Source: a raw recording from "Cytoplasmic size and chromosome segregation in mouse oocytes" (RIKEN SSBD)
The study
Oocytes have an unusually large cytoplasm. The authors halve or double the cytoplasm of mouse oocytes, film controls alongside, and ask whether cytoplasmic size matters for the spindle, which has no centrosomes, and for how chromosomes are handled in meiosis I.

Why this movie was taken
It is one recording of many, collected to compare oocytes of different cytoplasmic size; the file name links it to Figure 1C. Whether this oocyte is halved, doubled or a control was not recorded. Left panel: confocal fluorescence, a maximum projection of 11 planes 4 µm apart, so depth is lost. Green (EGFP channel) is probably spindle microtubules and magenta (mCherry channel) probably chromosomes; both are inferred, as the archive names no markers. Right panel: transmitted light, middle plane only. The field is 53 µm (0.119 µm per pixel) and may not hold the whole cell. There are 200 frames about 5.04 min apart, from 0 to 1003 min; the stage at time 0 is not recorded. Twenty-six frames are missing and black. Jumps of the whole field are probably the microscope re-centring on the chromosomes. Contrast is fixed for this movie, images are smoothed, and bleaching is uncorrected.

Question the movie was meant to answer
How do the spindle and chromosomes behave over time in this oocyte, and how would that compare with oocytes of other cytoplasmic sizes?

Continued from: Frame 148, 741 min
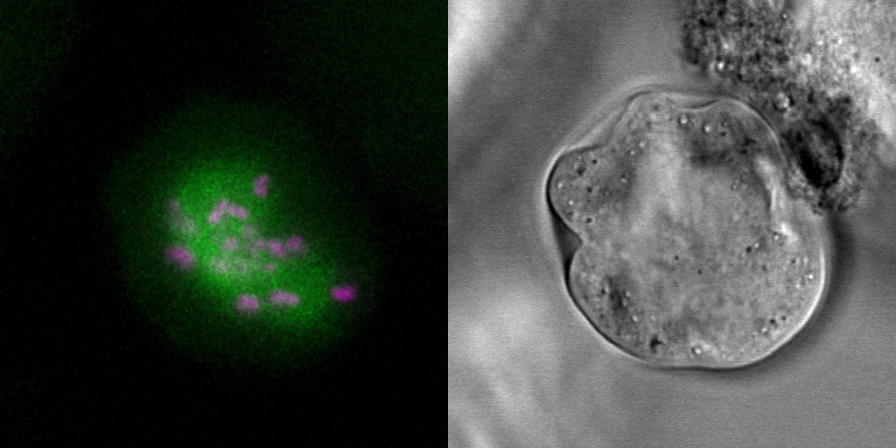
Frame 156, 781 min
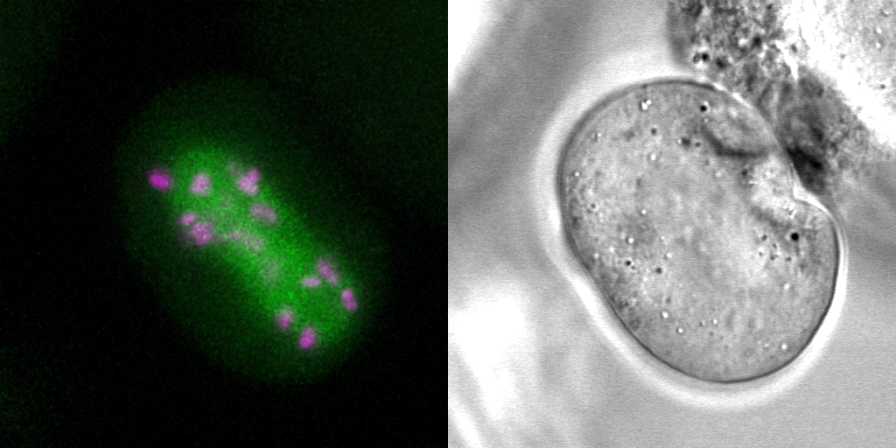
The polar body remains in an M-phase-like state, its chromosomes still unable to align even though the microtubule mass becomes a longer, narrower spindle-like structure. The mass is irregular and compact at 741 min but extends about 29 µm along the cell's long axis by 781 min, probably through antiparallel sliding and the cell's changing shape, with tilt contributing. Condensed chromosomes follow that length, spreading over about 26 µm against roughly 23 µm. They look sparser mid-spindle at 781 min, but faint bodies remain there and this distribution is not sustained, so it does not establish anaphase.

The cortex goes through another contraction and relaxation. A deep cleft forms by 761 min on the side away from the debris, is still folding inward at 766 min, and largely smooths out by 776 min. A shallower notch then deepens on the debris-facing side. Such shifting clefts suggest actomyosin contractility without the stable midzone cues that would hold a furrow in place, and the cell has not divided.

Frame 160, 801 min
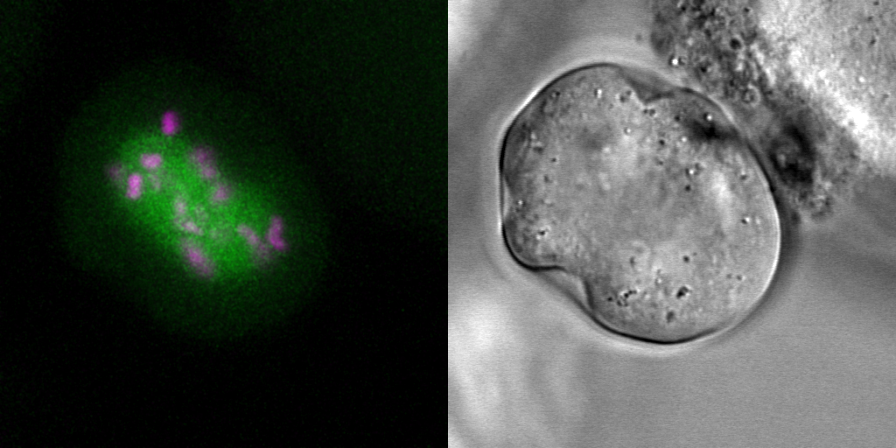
The polar body stays M-phase-like, and its spindle-like mass bends and then shortens as the cell contracts, still without aligning its chromosomes. At 786 and 791 min the microtubule mass curves, with its concave side toward the debris-facing notch. The inward-pressing cortex, or flow driven by it, is probably deforming a mass that lacks firmly anchored poles, although turning in depth could also produce the curve.

Chromosomes gather unevenly meanwhile, most in one arm of the bend and about four or five in the other. By 801 min they scatter along the whole mass again, so this was not anaphase. The mass is then straighter and about 25 µm long, against 29 µm at 781 min, and the chromosome spread falls from about 26 to 21 µm; tilt may account for part of this.

As the debris-facing notch eases, a new cleft appears on the opposite side by 801 min and the cell becomes rounder. This alternation again suggests actomyosin contractions not held in place by a stable midzone.

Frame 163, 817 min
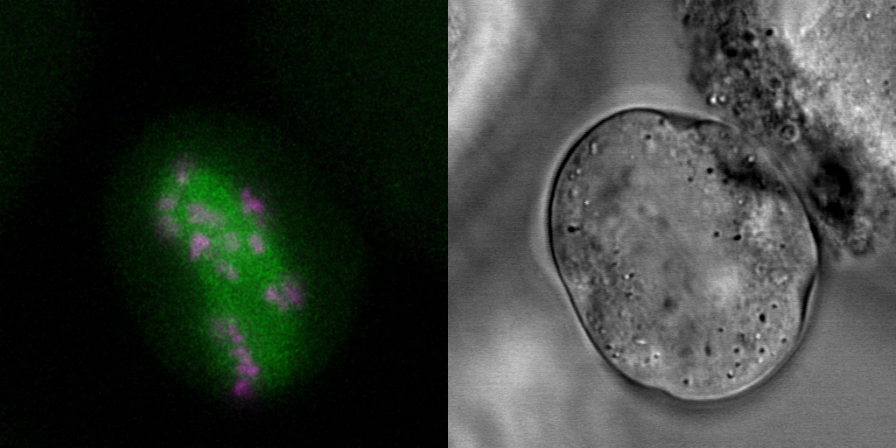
The polar body stays M-phase-like, and its spindle-like mass lengthens again as the cell relaxes, reversing the shortening seen at 801 min. The cleft on the side away from the debris has largely smoothed out by 811 min, while a fold sharpens on the debris-facing side and then eases by 817 min. The cell also becomes more oval. The microtubule mass turns by roughly 25–30° toward this new long axis and reaches about 29 µm, against 25 µm. Cell shape probably guides its orientation and allows antiparallel sliding to extend it, though tilt could produce part of the gain.

Chromosomes spread with it to about 27 µm, still without a plate. At 817 min about five small bodies line one flank near one end, perhaps along a shared microtubule bundle, while most others occupy the opposite half. Their different, looser arrangement at 811 min, and the pair still lying between these groups, argue for poorly balanced attachments rather than anaphase.

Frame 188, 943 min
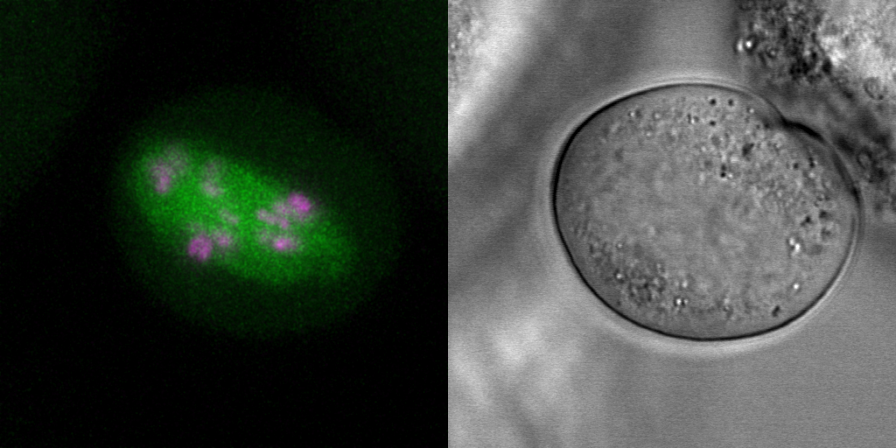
The polar body stays M-phase-like, but its contractions quieten late in this interval and its microtubules settle into a more regular, tapered spindle. The mass first lengthens to about 32 µm end to end by 857 min, curving with its concave side toward the debris-facing cortex. By 877 min clefts indent that side and the opposite one, and the mass shortens to about 26 µm and broadens, probably deformed by actomyosin contraction, though tilt could contribute.

From 902 min the cortex smooths, leaving one shallow notch. The mass re-extends to about 29 µm and turns with the cell's new long axis, and granules lie mainly along its flanks, as if excluded by its microtubules.

Chromosomes spread over about 30 µm at 857 min, but later span about 20 µm. Their grouping is broadly similar at 922 and 943 min, suggesting less shuffling and perhaps steadier attachments. They leave one spindle end largely clear but form no plate; scattered bodies still link the groups, so nothing establishes anaphase.

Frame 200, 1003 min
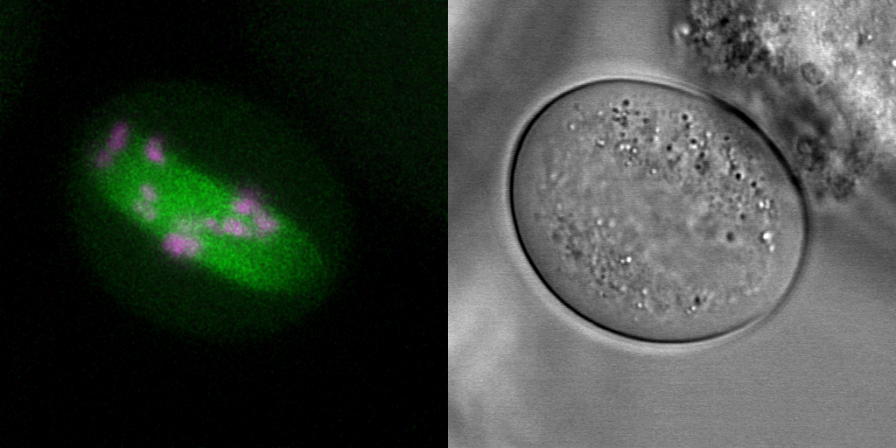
The polar body ends the recording still M-phase-like, with a steadier spindle and quieter cortex but chromosomes that remain unaligned. Its notch on the debris-facing side deepens at 953 min, eases by 973 min and is gone by 983 min, leaving a smooth oval cell, so actomyosin contraction has probably subsided.

The spindle stays about 29–31 µm long but becomes narrower, from about 15 to 13 µm, more evenly tapered and slightly brighter. Bleaching would dim it, so its microtubules have probably bundled more densely, though tilt or focus could contribute.

Chromosomes largely keep their grouping for an hour, strengthening the case for steadier attachments. Several occupy one tip while the opposite end stays clear, so some are probably attached to one pole only. With bodies still scattered between, this is not anaphase.

Overall, the oocyte aligned its bivalents and completed homologue separation, but its polar body never formed a plate. The unknown size class and the oocyte's later fate prevent any conclusion about cytoplasmic size.

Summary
Meiosis I reduces chromosome number by building a centrosome-free spindle, pulling homologues apart and discarding one set. This oocyte kept its germinal vesicle until about 45 min; the nucleolus shrank at 50 min and was gone by 55 min. Microtubules formed a ball around the bivalents (76–126 min), probably through chromosomal nucleation and MTOCs, which stretched from about 146 min into a blunt spindle about 35 µm long by 181–192 min. Congression was slow, probably through a prometaphase belt: one bivalent sat at a tip until 282 min but had joined the rest by 297 min, and an approximate metaphase plate formed by 343 min. Anaphase probably began near 449 min. The cortex bulged by 454 min, homologue sets reached at least 34 µm apart by 504 min, and the two spindle halves were visibly separate by 549 min. Both cells kept condensed chromosomes, with no nucleus visible. From about 590 min the recording follows the probable first polar body, which stayed M-phase-like and never formed a plate.

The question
The movie answers the first half partly and the comparison not at all. Spindle stages, congression and homologue separation are clear (111–343 and 449–504 min), with no persistent lagging chromosome visible at 484–504 min. Projection hides tilt: shortening at 252 min fits tilt, whereas the brightening at 413–428 min suggests real compaction too. Correct segregation of every homologue cannot be confirmed. The spindle's centre neared the projected cortex slowly, from about 17 µm at 111–126 min to 11 µm at 449 min. Size class is unrecorded. The visible cortex fits a circle roughly 65–70 µm across, only a minimum if the oocyte is not round. Three other recordings reach spindle lengths of about 29, 29 and 22 µm in metaphase I or before it, so this one is the longest. Two of them separate homologues at roughly 470–490 min, and the third shows no anaphase in frames sampled to about 820 min. Their classes are also unrecorded, so the difference cannot be tied to size. Comparison needs each oocyte's class and volume, with three-dimensional spindle shape, alignment and anaphase timing.

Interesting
1. The probable polar body is large (about 36 by 27 µm at 615 min). At anaphase the spindle's near edge was still about 3 µm inside the projected cortex, and no zona is apparent here to confine the bulge; either may matter. In other work, oocytes that fail to polarise and move their spindle make large polar bodies [PMC4074394]. Size is fairly certain, cause is not. Test: track spindle position in three dimensions and perturb actin-driven migration.

2. The polar body sustains a spindle-like structure for about 400 min without aligning its chromosomes. This may be common: in another recording (2014_1_31_L6) the polar body is also unaligned in frames sampled from about 650 to 990 min while its oocyte forms a meiosis II plate, and in a third (2014_3_19_L23) a polar body divides with its chromosomes spread between both halves. Poor poles or unbalanced attachments may be typical of polar bodies whatever their size. Non-alignment is clear; mechanism is a guess. Test: label kinetochores, MTOCs and checkpoint protein MAD2, and compare polar bodies of different volumes.

3. Shifting cortical clefts deform the polar body (590–877 min), then subside by 983 min as its spindle becomes tapered and slightly brighter. Contractility may disturb spindle order, or both may reflect changing cell-cycle state. The association is moderately sure, causation unproven. Test: inhibit ROCK or locally activate RhoA while imaging myosin and microtubules.

